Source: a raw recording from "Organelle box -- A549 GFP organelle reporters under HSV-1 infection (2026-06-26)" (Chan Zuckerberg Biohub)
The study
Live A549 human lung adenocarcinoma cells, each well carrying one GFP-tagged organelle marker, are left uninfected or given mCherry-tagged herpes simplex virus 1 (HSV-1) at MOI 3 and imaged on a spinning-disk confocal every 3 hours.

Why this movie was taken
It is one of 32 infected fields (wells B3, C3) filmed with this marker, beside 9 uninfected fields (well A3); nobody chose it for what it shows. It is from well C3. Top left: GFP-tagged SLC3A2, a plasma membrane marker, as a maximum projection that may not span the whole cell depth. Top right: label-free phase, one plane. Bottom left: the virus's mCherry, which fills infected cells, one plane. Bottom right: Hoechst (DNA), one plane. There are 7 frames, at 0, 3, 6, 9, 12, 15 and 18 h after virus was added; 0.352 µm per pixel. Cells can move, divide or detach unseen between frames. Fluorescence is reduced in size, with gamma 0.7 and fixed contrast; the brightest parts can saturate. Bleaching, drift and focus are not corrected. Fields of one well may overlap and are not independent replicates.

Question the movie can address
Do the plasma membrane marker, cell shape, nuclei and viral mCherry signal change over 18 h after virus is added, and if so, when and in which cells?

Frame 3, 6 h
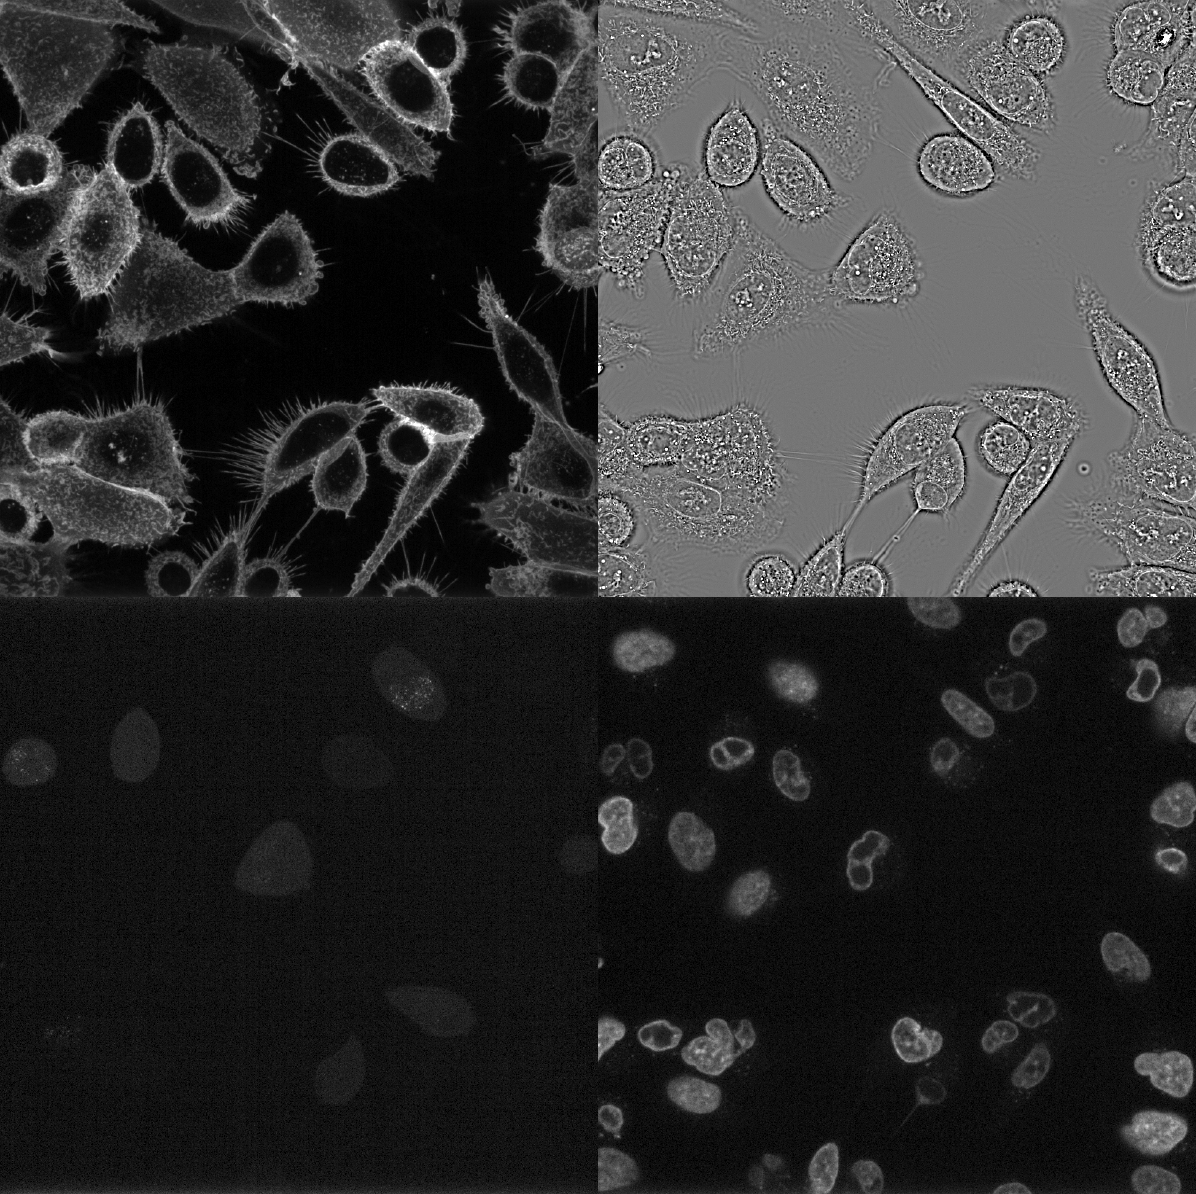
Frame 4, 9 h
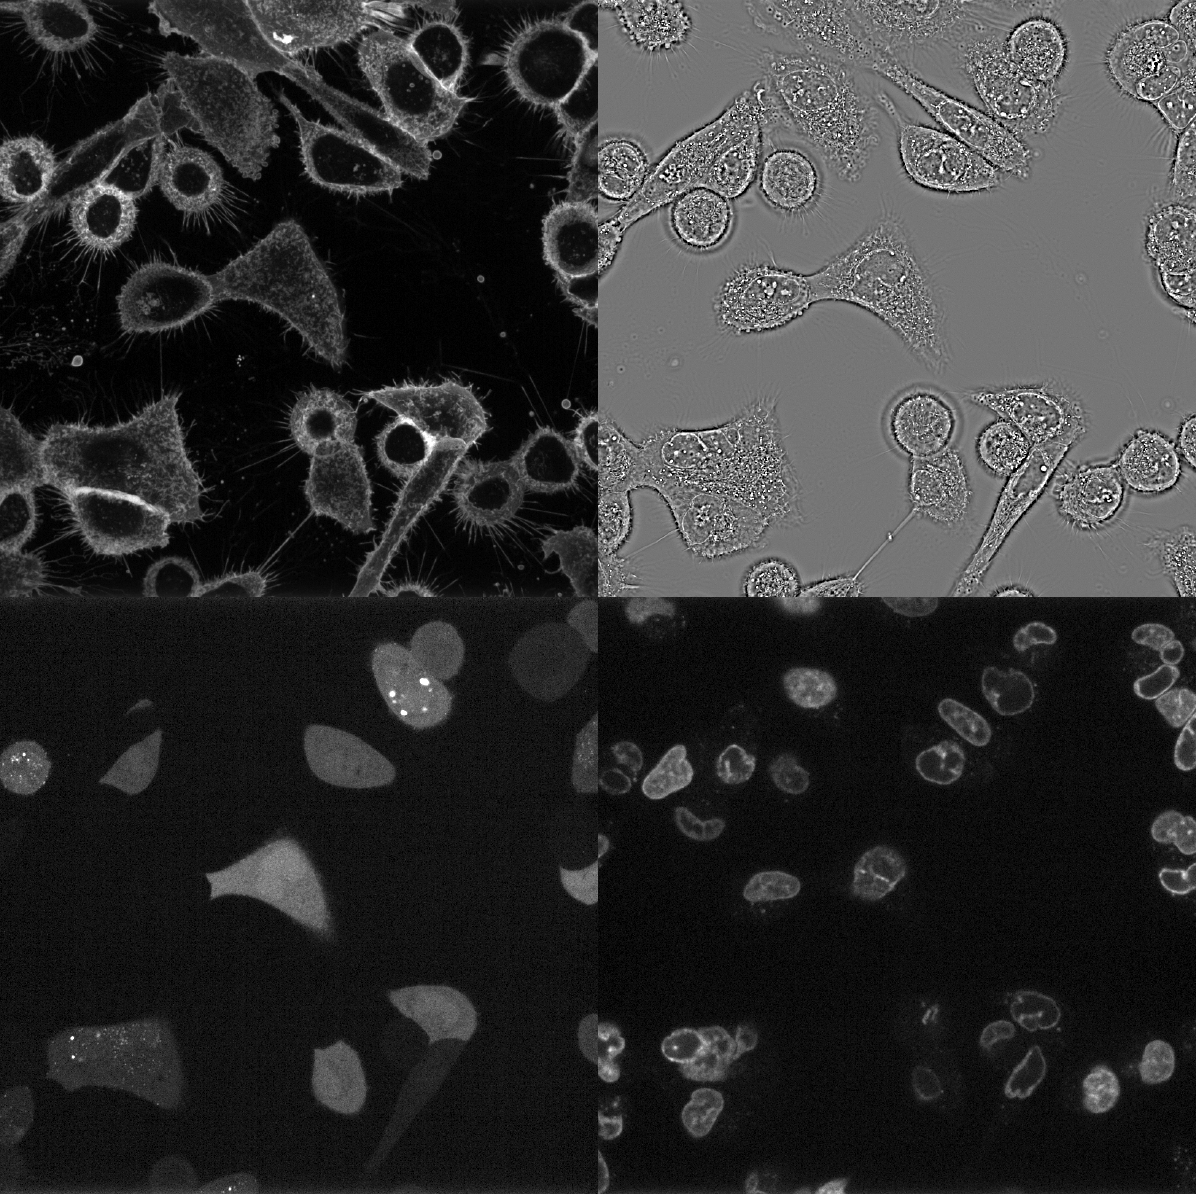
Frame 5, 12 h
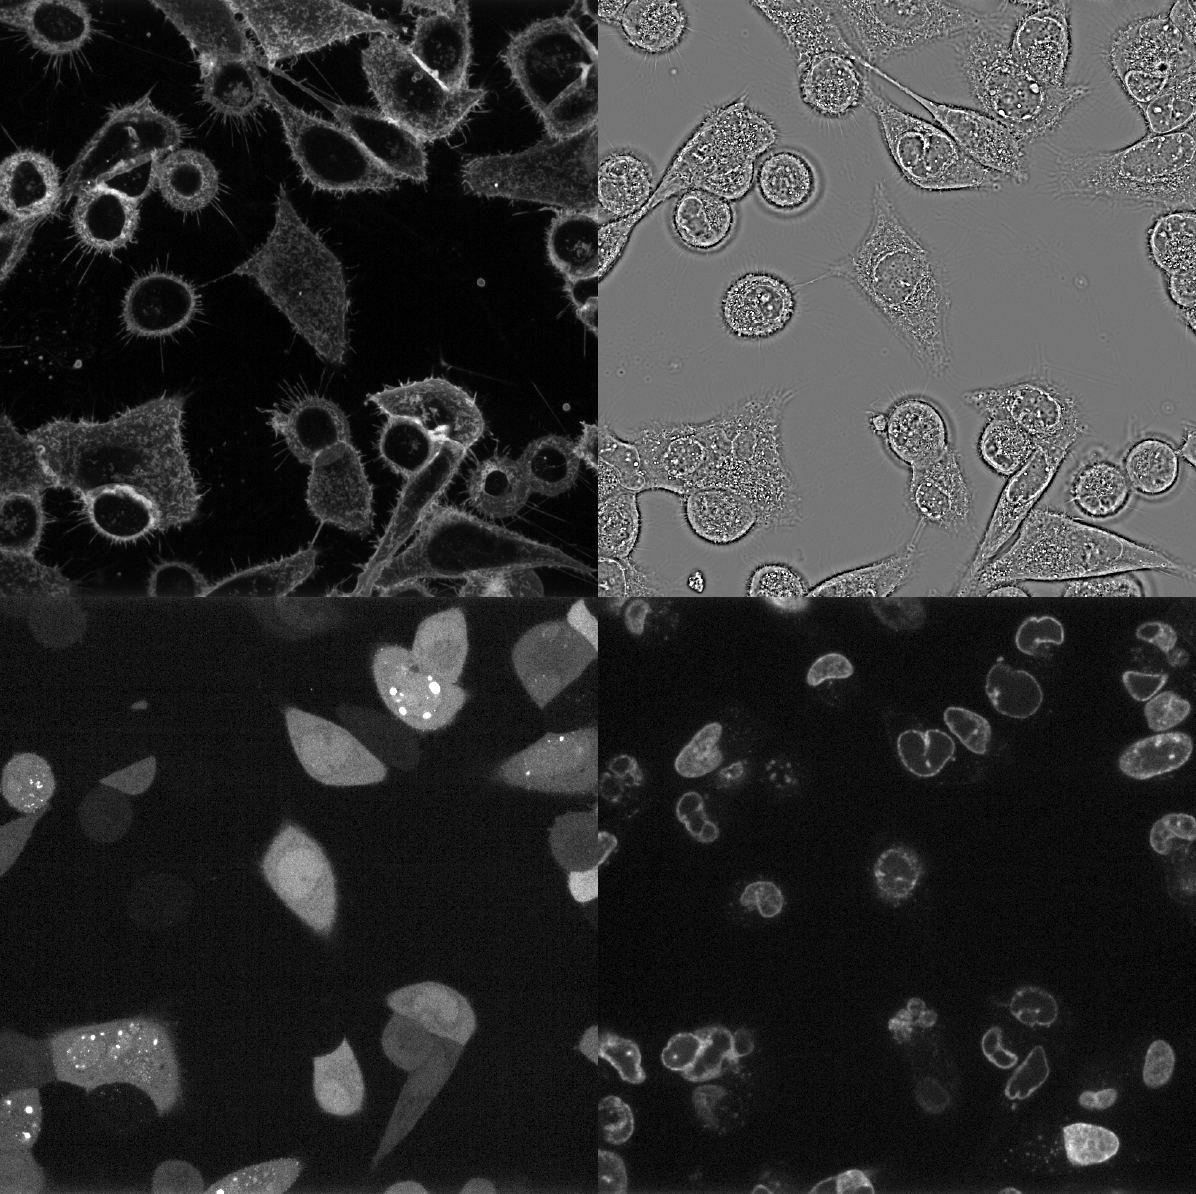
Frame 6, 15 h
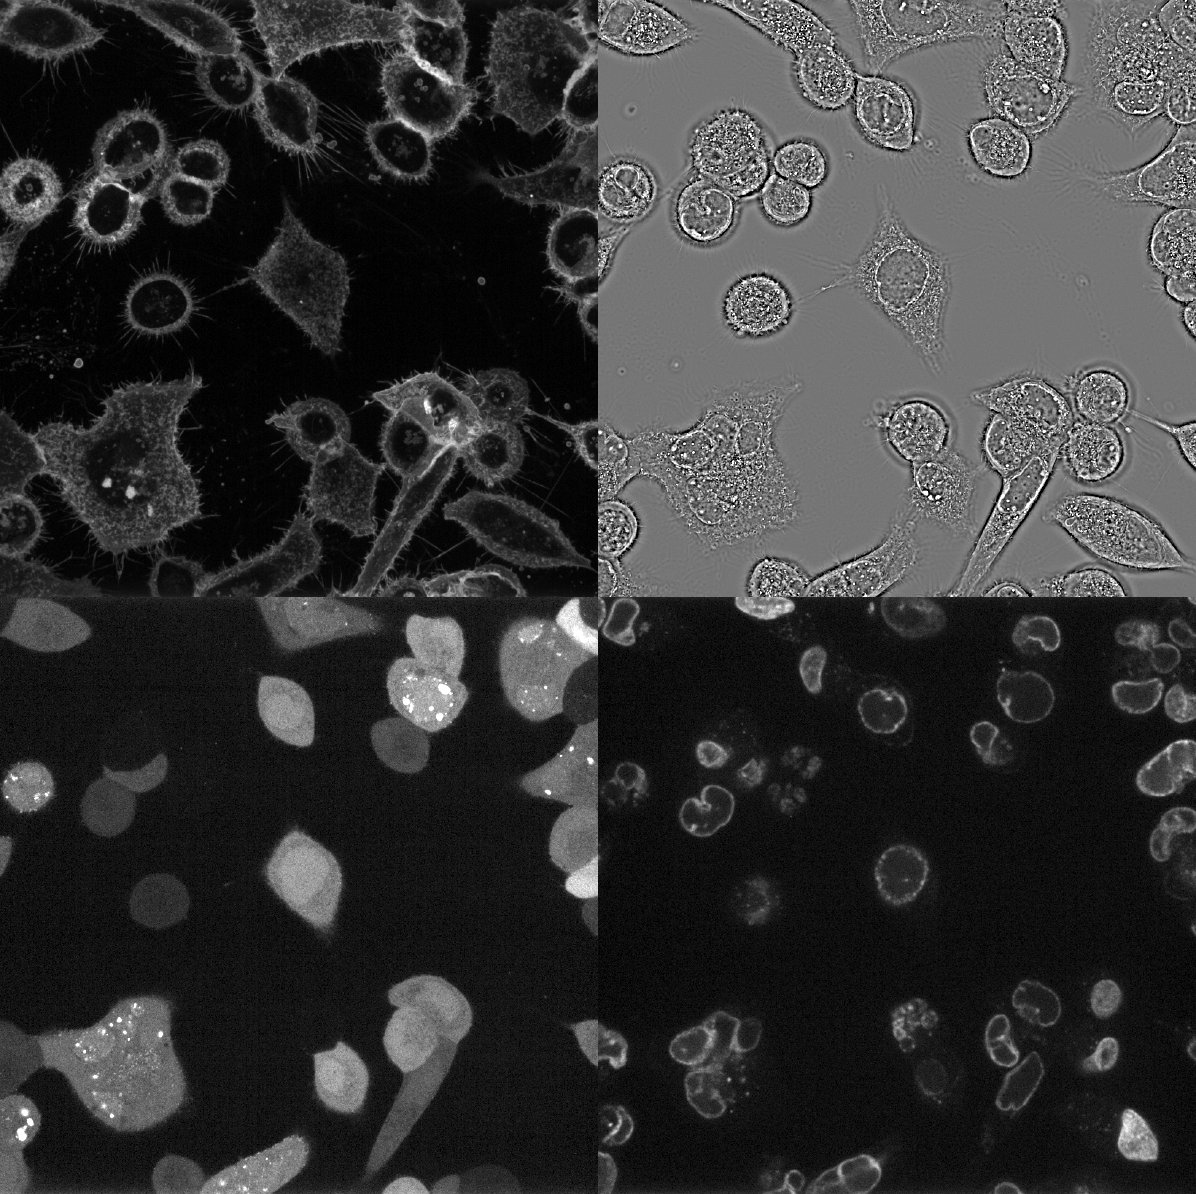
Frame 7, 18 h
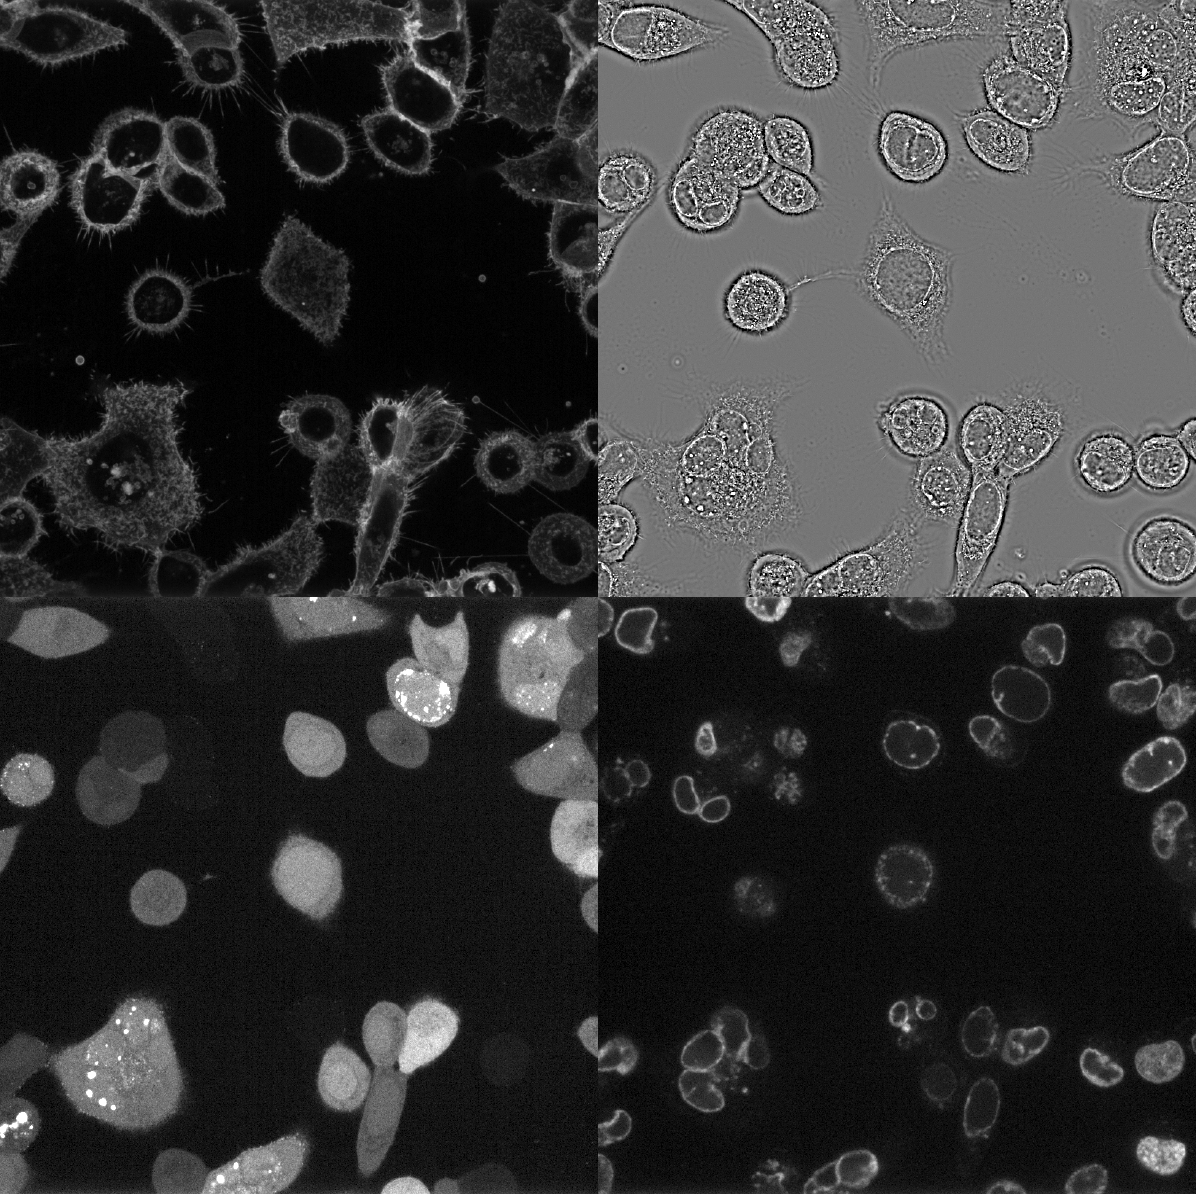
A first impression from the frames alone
Stepwise probable syncytium in which SLC3A2, itself a known fusion-regulatory protein, is overexpressed. Frames: one SLC3A2 border disappears between 6 and 9 h and a second between 12 and 15 h. Each time mCherry becomes even across the joined territory and another hollow nucleus lies inside it. Established: HSV-1 glycoproteins can fuse neighbouring cells, usually little in non-syncytial strains. CD98 heavy chain was also studied as fusion regulatory protein 1 because antibodies to it alter fusion caused by other viruses. Inference: tagged SLC3A2 could make these cells more fusion-prone, so the marker might contribute to the event it reports. No effect of the tag is shown here.

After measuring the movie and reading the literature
One herpes-infected lung cell merges with two neighbours
In this herpes-infected field one flat lung cell merges in turn with two neighbours, losing the membrane between them and sharing the viral red protein, which looks like ordinary virus-driven cell fusion, and whether the green membrane tag plays any part was not tested.

The tests that would settle this cannot be run here: no z-stack of the interface, no dye mixing, no fusion block, and no other marker line. What follows is fusion inferred from several signs, with its cause untested.

HSV-1 carries its own membrane-fusion machinery, but fusion of infected cells is said to be rare (PMC5962101). Does a flat cell here really merge with two neighbours, and does the GFP-tagged SLC3A2 matter?

Both of the target cell's two borders are lost. At 6 h a small upper-left cell alone has faint mCherry and a ring-like nucleus. By 9 h its border has gone (ridge to flank 4.4 falls to 1.07), mCherry fills both and the ring nucleus lies inside. The lower cell is the stronger test. At 12 h it is nearly dark, 9 units against 233, behind an intact border (ridge 13.5). At 15 h the two halves read 275 and 277, and its nucleus has turned hollow.

Some measurements do not help. After step 2 the ridge stays at 5.3 and 4.0; by eye this is bright GFP spots near the old interface, not a line, but spots were not masked. On a line through the nuclei mCherry is 363 against 287. The donor was not diluted; its median rose, so synthesis must add to any mixing. A maximum projection could hide a weak border, and single planes could hide overlap; I put that at 8% for step 2 and 15% for step 1. Similar mCherry alone proves nothing: one pair reached it with a border intact, and one dark nucleus of 125 tracked steps rose by 265 in 3 h.

A like event is clear in 1 of 3 other infected movies, C_3_2 (ridge 3.1 to 1.36), giving 3 clear border losses in 2 of 4 infected movies. One more in this field is possible, but its ridge stays near 2. I saw none in 2 uninfected movies, not all frames viewed; one holds a multinucleate giant cell, so nuclear number is not evidence.

The tag's role is untested. At 18 h 57 of 75 close pairs keep an mCherry step and 66 of 75 a GFP ridge (rough), so carrying it is not enough. The record does not say it is overexpressed. Antibodies to CD98hc alter fusion by fusion proteins, and HSV-1 recruits it to the nuclear membrane (PMC8146395).

What remains new beyond PMC5962101 is only a live, two-step example in A549 cells.

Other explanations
1. Overlap or a border hidden by projection: about 8% for step 2, 15% for step 1. For: GFP is a maximum projection that may not span the cell, mCherry and Hoechst are single planes. Against: mCherry spans the joined territory within one plane, the nuclei lie in that plane, and a strong ring is absent for two frames.
2. Independent late infection reaching similar mCherry: about 4%. For: one other dark nucleus rose 265 in 3 h; the donor is not diluted. Against: border loss in the same interval; the other 12 to 15 h rises reached at most 144 (17 steps). In B_3_4 a pair with near-equal mCherry kept a clear GFP border, so equal mCherry alone is not proof.
3. Failed division or polyploidy: explains some multinucleate cells, such as a control giant cell (A_3_4, folder other8) with several nuclei that shows condensed chromatin at 3 h and is one multinucleate cell at 6 h. It cannot explain separately bordered cells merging.
4. Engulfment: under 3%. It should leave an internal border and a dark cell.
5. Tagged SLC3A2 promotes the fusion: about 7%, not exclusive with fusion. For: antibody literature on CD98hc. Against: most close pairs stay separate; no merger seen in 2 uninfected fields of tagged cells. Neither tests a modest effect.

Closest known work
Nearest opened: PMC5962101 (passages read), HSV-1 fusion in Vero cells. Says fusion rarely occurs in HSV-1 infection, syncytial mutations in gB, gK, UL20 or UL24 cause it, and salubrinal makes wild-type virus fuse cells. Same: HSV-1 syncytia. Differs: immunostained Vero cells, drugs and mutants; the passages read show no live sequence and no CD98. Left as new: only a live two-step example in A549.
PMC8146395 (passage read): review; HSV-1 recruits CD98hc and beta1 integrin to the nuclear membrane for de-envelopment; anti-CD98hc antibodies enhance or inhibit cell-cell fusion. Differs: egress, not fusion between HSV-1-infected cells.
PMC10562705 (passages read): review; CD98hc named FRP-1 in Newcastle disease virus fusion; cites Hirohata 2015 on HSV-1.
PMC6406291 (passages read): CD98 and beta-integrin interact with HSV-1 gB, gH, UL31 and US3. About VAPB and egress.
PMC4505654 (Hirohata 2015): could not be opened.
PMC8472851 (passages read): review of HSV-1 fusion and syncytial mutations; no CD98 passage returned.
PMC10535440 (passages read): UL24 mutant, syncytial plaques.
PMC8706699 (searched): no CD98 match.
PMC6199859 (not opened, abstract): drug-treated A549 cells become polynucleate giants without virus.

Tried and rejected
Nuclear count as evidence of fusion: rejected, since multilobed nuclei and multinucleate cells occur before mCherry and in an uninfected field.
Nuclear-pair survey: rough only. It found the target pair at 15 h (ratio 0.85, ridge 1.99) but not at 18 h, and pictures of other candidates showed single cells, lobes of one nucleus or distinct neighbours. It cannot give a fusion rate.
Dark-nucleus tracking: first run failed, rerun as; it missed the target nucleus.
Main upper right: by eye a merger, but the ridge measure does not confirm it; downgraded to possible.
B_3_0 trio: mCherry converges, GFP borders persist; not counted.
B_3_4 giant cell at upper right: appears to enter the field; not counted.
B_3_4 lower cell: two outlines at 0 h, one at 3 h; could be overlap.
C_3_2 upper binucleate cell: a dying or dividing cell lies over it at 6 h; origin unclear.
Area gain as evidence: dropped, because the lower cell's own area was not measured.

